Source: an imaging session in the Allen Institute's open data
# Three beats to a picture: inhibitory neurons in the visual cortex of a mouse ring at rest but not on the run

A picture appears for a quarter of a second and disappears. If this mouse is running, the inhibitory neurons of its primary visual cortex answer with one surge. If it is standing still, they often answer three times: when the picture comes, when it goes, and once more while the screen is blank. With the pictures repeating, most of the inhibitory network in the upper cortex then pulses about four times a second, three times faster than the stimulus.

The pulsing does not mean that the animal has stopped attending. This mouse earned most of its rewards standing still, and often answered too late while running, when its interneurons responded most strongly. Beneath the fast rhythm lies a much slower process. A minority of cells near the surface are active at rest, fade over some twenty seconds of running, and take about as long to return.

## The circuit and the experiment

Cortical inhibition comes from several families of neurons. Parvalbumin cells act near the cell bodies of excitatory neurons, and somatostatin cells on their dendrites. VIP cells mainly inhibit other interneurons, and Lamp5 cells spread slow inhibition through the top layers. In this five-month-old female, inhibitory neurons of every family could make the calcium sensor jGCaMP8s. The recording therefore shows them working together, but any family name given to a cell below is a guess.

The sample is 449 active cells at eight depths in a column 400 µm wide, from 46 µm (layer 1) to 321 µm (around the bottom of layer 2/3). "Upper" means the 173 cells at 46–125 µm, and "deeper" the 223 at 202–321 µm. Activity is given as a percentage of each cell's baseline fluorescence (ΔF/F). Each cell was sampled about eleven times a second, so finer timings are averages over many pictures.

The task is the Allen Institute's standard one. A photograph flashes for 250 ms every 750 ms, and the mouse earns water by licking within 0.75 s when it changes to another of eight. About 4% of flashes are omitted. By protocol, this stage introduces photographs that the mouse was not trained on. Five minutes of grey screen came before and after the hour-long task, and a repeated film clip ended the session.

The mouse ran in bouts, for 18% of the hour. During the first 33 minutes it reported 66 of 133 changes, while licking to about 15% of unchanged flashes. Then it quit and reported none of the remaining 153. The same cells can thus be compared while it ran, while it worked standing still, and while it stood idle.

## A network that rings at rest

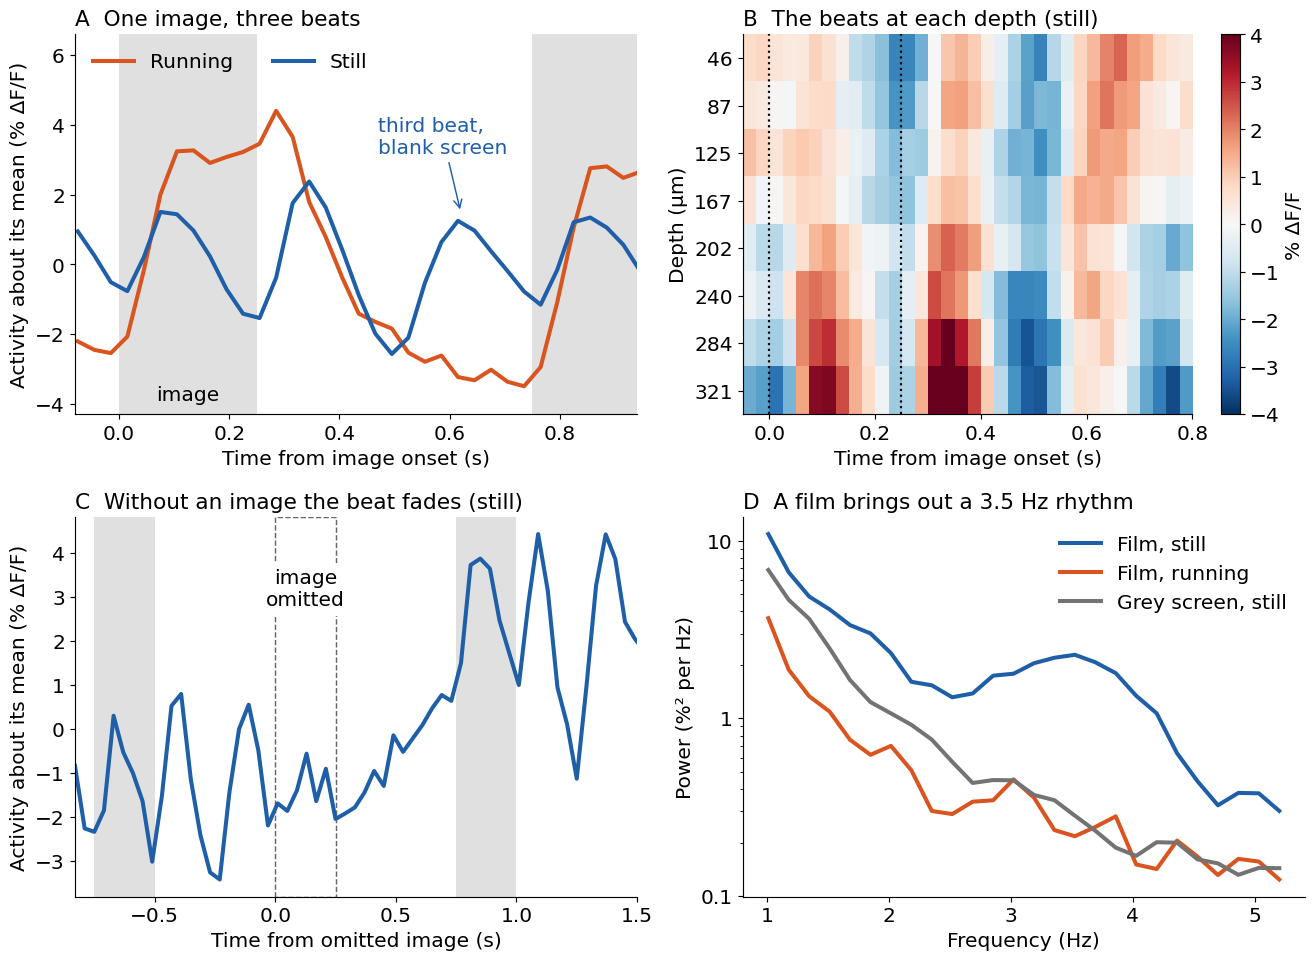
**1. Three quarters of the cells give an extra beat to a blank screen.** In the still mouse, population activity peaked 0.09, 0.35 and 0.63 s after a picture appeared (panel A; grey bands mark pictures). The first two peaks follow the picture's onset and offset. The third has no event on the screen to explain it, yet it rose 3.7% from the deep trough before it, against 2.2% for the response to picture onset. It was significant in 341 of the 449 cells and followed seven of the eight photographs. It came and went from flash to flash, standing out clearly after about half of them.

Running removed it from the population average. Activity then climbed during the picture and fell through the gap, and only 99 cells rose at the time of the third beat, against 301 in an equal number of still flashes. At rest, 56% of cells were modulated more strongly at 4 Hz than at the flash rate itself. During running only 2% were. The beat returned gradually after a run, reaching about a quarter of its full size in the first five seconds and its maximum after 20–30 s.

The beat occurred without licking, and the wheel showed no matching tremor. The surrounding mesh of inhibitory axons and dendrites also pulsed, but 272 cells kept their third beat when that background was subtracted in full. Nearly all cells brightened together, which is hard to explain by the brain shifting under the microscope.

Other work has described 3–5 Hz oscillations that are evoked by visual stimuli in awake mice (Einstein et al., 2017) and tied to the loop between thalamus and cortex (Nestvogel and McCormick, 2022). The third beat is probably one cycle of that rhythm. A wave of activity would be followed by a pause and then a thalamic rebound. The arousal of running might prevent the rebound, although Einstein and colleagues saw their rhythm in aroused mice too. The thalamus was not recorded here.

**2. The rhythm needs visual input, but seems to set its own pace.** When a picture was omitted, only a faint fourth beat took its place, about a third the size of the one before, and no fifth followed. The pulsing resumed with the next picture (panel C). The cells are therefore not keeping time with the expected sequence. They behave like a damped resonator that must be struck again and again.

The film suggests that the frequency belongs to the circuit. With the mouse still, the population oscillated in a broad band around 3.5 Hz (panel D). Power at 3–4.5 Hz was about six times that seen at rest before a grey screen, and nearly seven times that seen while running, which the mouse did only in the first three showings. The film did not dictate the individual cycles, which hardly lined up between showings (correlation 0.06). A 3.5 Hz cycle lasts about 0.28 s, which is also the interval between the second and third beats in the task. The task's onsets and offsets, 0.25 s apart, may happen to strike the circuit close to its natural period.

Similar oscillations have been reported to emerge as stimuli become familiar over days (Gao et al., 2021). Here the third beat was present in the first five minutes with the new photographs, and it did not grow over the hour. It was, if anything, about a quarter smaller after the mouse quit. Neither long acquaintance with these pictures nor loss of interest was needed, although weeks of training on the same flash timing may have contributed.

**3. Deeper cells beat harder and slightly earlier.** The 4 Hz modulation was about 2.5% in cells at 284–321 µm and about 1% in upper cells. At depth the onset and offset beats dominated, whereas near the surface the third beat was the highest (panel B).

The network was tightly synchronised, with 80% of cells peaking within a 40 ms window of each 250 ms cycle. Within that window the cells kept a consistent order between the working and idle periods (rank correlation 0.72). Cells at 240 µm came first, the deepest cells about 10 ms later, and layer 1 cells about 23 ms later. Upper cells as a group trailed deeper cells by about 12 ms. A lag of 14 ms separated the shallowest and deepest levels, which were imaged at the same instant.

This order roughly fits a volley that enters the middle of the cortex and spreads upward. It is only suggestive, because cell types handle calcium at different speeds, and that alone could produce lags of this size.

## Running acts on two timescales

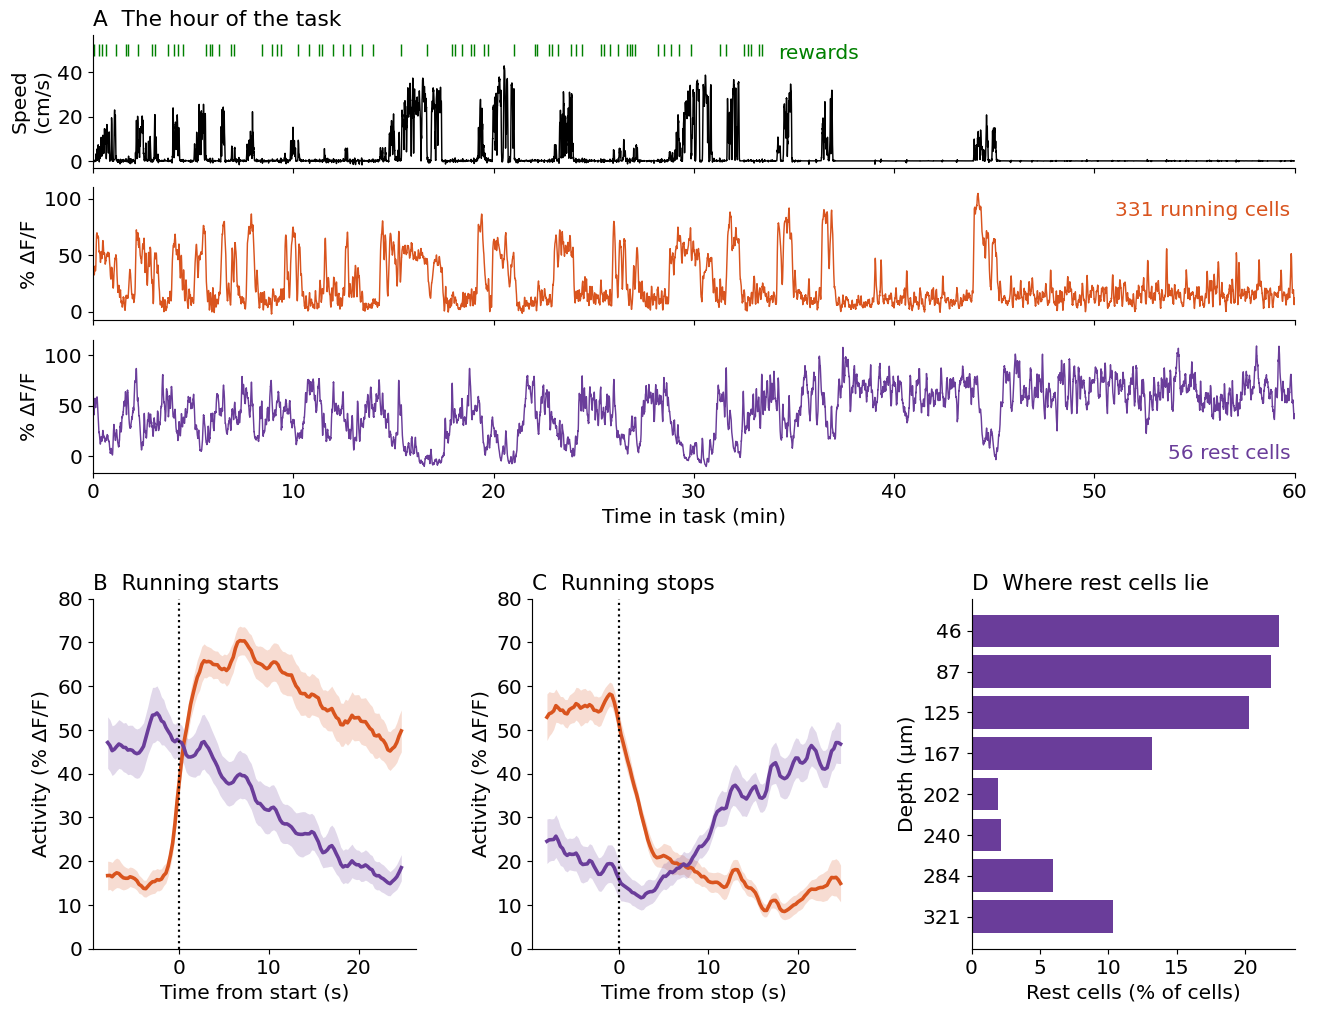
**4. Most cells follow running within a second or two, while a superficial minority follows it over tens of seconds.** Running raised activity in 331 cells (74%), by a median of 38% of baseline. It lowered activity in 56 cells (12%), by a median of 28%, or 18% counting only the time before the mouse quit. Call these running cells and rest cells, though they lie along a continuum. Each cell's relation to running was stable between the early and later parts of the task (correlation across cells 0.91). Rest cells made up 21% of upper cells but only 5% of deeper ones, and were almost absent at 202–240 µm (panel D).

The two groups are not mirror images. Running cells jumped as a bout began and had lost most of their extra activity four seconds after it ended. Rest cells barely changed at first. They stood at 47% above baseline at the start of a bout, 43% after four seconds and 19% after twenty (panel B; shading is the standard error). After a stop they stayed low for several seconds and needed 20–25 s to recover (panel C). Running cells best tracked the most recent second or so of running, whereas rest cells best tracked a fading memory of it with a median time constant of 16 s. Rest cells picked out early in the task gave 14 s when measured later.

The inhibitory network thus passes through a sequence of states. Both groups are active in the first seconds of a run, running cells dominate late in the run, and both are quiet just after it. The same running speed can meet quite different mixtures of inhibition, depending on the preceding half minute.

A sluggish sensor cannot explain this, since rest cells followed the 4 Hz rhythm at least as well as running cells did. A weaker slow sag was shared by the whole tissue, running cells included (panel B), and shadowing by dilated blood vessels may contribute to it. But in uncorrected fluorescence the slow decline of rest cells was about three times that of the tissue around them. In the top four levels, the nearest neighbour of a rest cell was a running cell about two times in three.

Rest cells are more than simple integrators of locomotion, however. They fell by 16% of baseline within 2–4 s of a rewarded change even when the mouse did not run, although about half of this undid a rise in the preceding seconds. They were most active after it had quit (panel A). The scene may matter too. Before a grey screen they were only about half as active at rest, and only 57% of them still decreased with running, whereas 89% of running cells still increased. The mouse moved there for under a minute and a half, mostly slowly.

Bugeon et al. (2022) found that interneuron subtypes that are more active in resting, oscillatory states express more inhibitory acetylcholine receptors, and that one Lamp5 subtype is among them. A reasonable guess is that the rest cells include such Lamp5 cells, and that a neuromodulator acting through slow receptors turns them down. Their recovery after a run takes about as long as the return of the third beat, so one slowly clearing arousal signal may govern both.

## When the picture fails to come

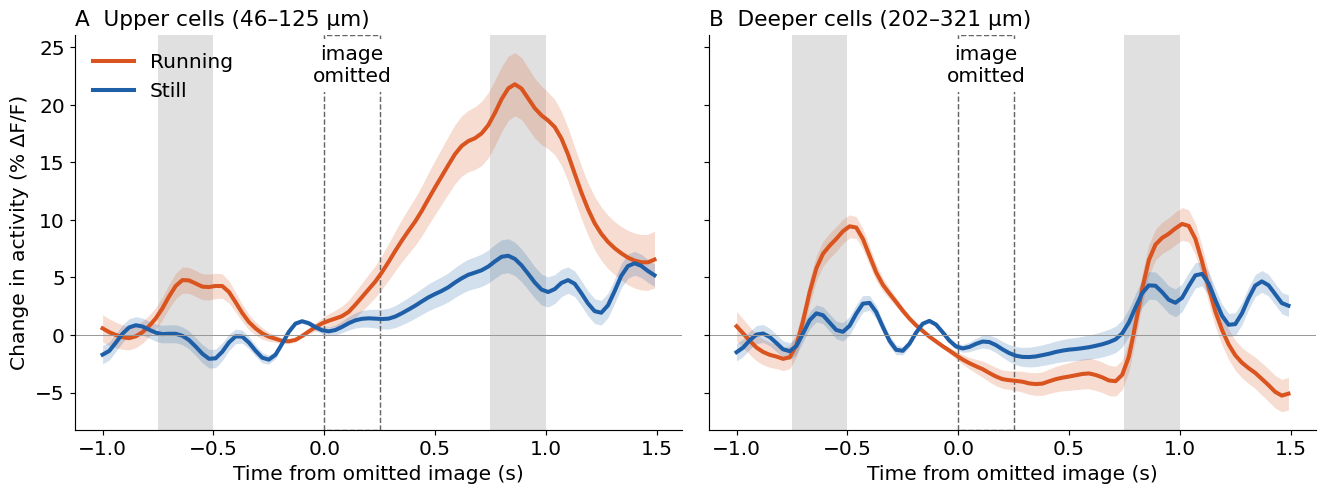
**5. Upper cells ramp through the gap, three times as strongly during running.** An omission divided the network. In the still mouse, about 40% of cells rose during the long blank and 24% fell below their usual course. About half of the upper cells rose, and few of them fell. Among deeper cells, risers and fallers were about equally common and largely cancelled in the average.

By the end of the blank, upper cells had climbed 5% at rest (118 omissions) and 16% during running (30 omissions). The mouse did not measurably change speed during the blank. The ramp belonged mainly to running cells, of which 49% showed it at rest, against 14% of rest cells. Much the same cells rose and fell before and after the mouse quit (correlation 0.84). The resting ramp was, if anything, larger afterwards, at about 6% against an uncertain 1–3%. It therefore does not depend on working for reward.

Such ramps are a known property of VIP cells in this task, but they were reported to be prominent with familiar pictures and weak with new ones (Garrett et al., 2020). Their strength here is therefore somewhat unexpected. The mixed population may include other ramping types, or the pictures may have lost their novelty quickly.

The ramp need not signal surprise. It grew smoothly and turned down only when the next picture arrived. The simplest mechanism is that each picture recruits inhibition onto these cells, and that a missing picture lets them drift up toward a level set by arousal. That would explain both the steeper climb during running and the simultaneous decline of picture-driven cells.

## Seeing and acting

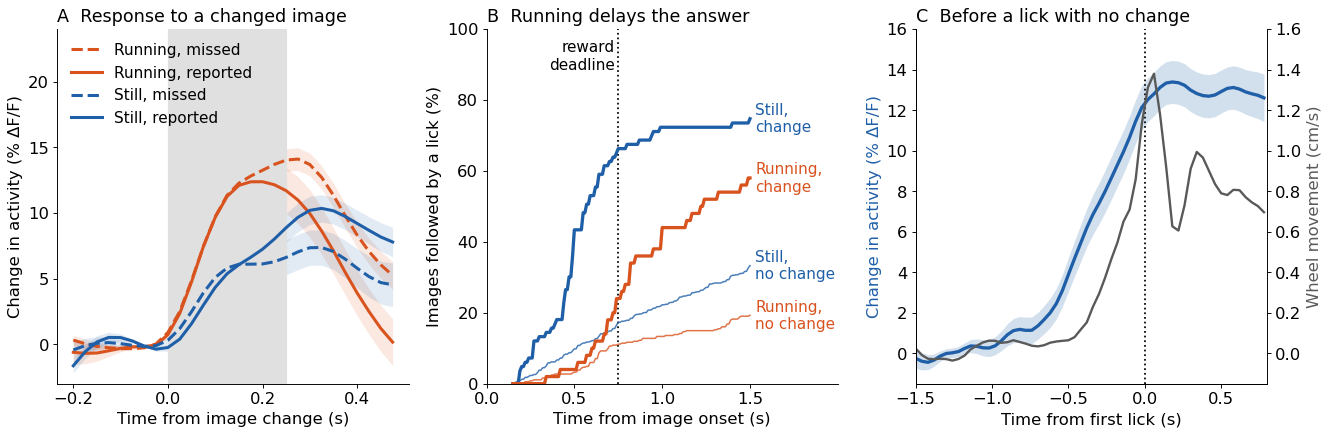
**6. During running the cells responded twice as strongly to a change, but the mouse answered later.** During the picture itself, the interneurons' response followed the animal's state rather than its success (panel A). While running, it was 10.4% for missed changes and about the same for reported ones. In the still, working mouse it was 5.0% and 5.5%, and it fell to 3% after the mouse quit. Running lifted the response to repeated and changed pictures alike. The extra response to a change, over the repeat before it, was about 5.5% whether the working mouse ran or stood.

Running also made each flash more informative. From the rise in activity caused by a single repeated flash, the photograph could be identified 88% of the time during running and 35–55% of the time at rest, where chance is 12.5%. The cells' responses differed more between pictures during running, and shared about half as much of their fluctuation. The resting network had not lost the picture, however. Its standing pattern of activity, which carries over from earlier flashes, identified the photograph at least 95% of the time in every state.

Yet while it was working, the mouse reported 54 of 83 changes in time when still (65%) and only 12 of 50 when running (24%). The signal was not lacking in this part of cortex, for the cells identified the new photograph on all 38 running misses. Many of these were simply late answers (panel B). On 17 of them the mouse braked and licked within 0.75 s after the deadline, where chance would give three or four. Its typical answer took 0.8 s when running and 0.5 s when still.

Allowed 1.5 s, the running mouse licked after 58% of changes and 19% of unchanged pictures, and the still mouse after 75% and 33%. It thus told them apart about equally well in both states. The cost of running probably lay downstream of vision, in a lower readiness to lick and the time needed to slow down. Nor did the resting rhythm seem to impair seeing: a strong beat beforehand preceded reports, if anything, more often than misses.

**7. Most of the network rises about half a second before a lick.** The stationary mouse began 105 isolated bouts of licking with no change on the screen. Compared with matched moments in the flash cycle, population activity began to climb about 0.6 s before the tongue reached the spout (panel C). Between 0.35 and 0.1 s before contact, 362 cells (81%) were significantly raised, and the population was up by 8.6%. That is larger than its early response to a real change at rest.

This need not be a decision forming in visual cortex. The wheel began to stir about 0.4 s before the lick, so the body was already moving through most of the rise. The rise persisted, at 6%, in the third of licks with the least wheel movement, but movements of the face were not measured. Running gave a similar warning. Running cells rose before the wheel reached running speed in 27 of 28 starts, but not reliably before its first small movement. Most likely a broad arousal or motor signal reaches these interneurons at about the time the animal begins to shift its posture.

## What this session adds

In this mouse, behavioural state changed the timing of inhibition as well as its amount. At rest, pictures often set off a brief, nearly network-wide oscillation, and a superficial group of cells stayed tonically active. Running replaced the oscillation with one strong response per picture, steepened the ramps when a picture was missing, and slowly withdrew that superficial group. Quitting the task altered the rhythm and the ramps less than running did.

These are observations from one column in one animal, with calcium standing in for spikes and with no measure of pupil size or of excitatory neurons. The thalamic origin of the beat and the identity of the rest cells remain hypotheses. If they are right, thalamic bursts should precede each third beat, and the rest cells should prove to be a molecularly distinct set of interneurons.

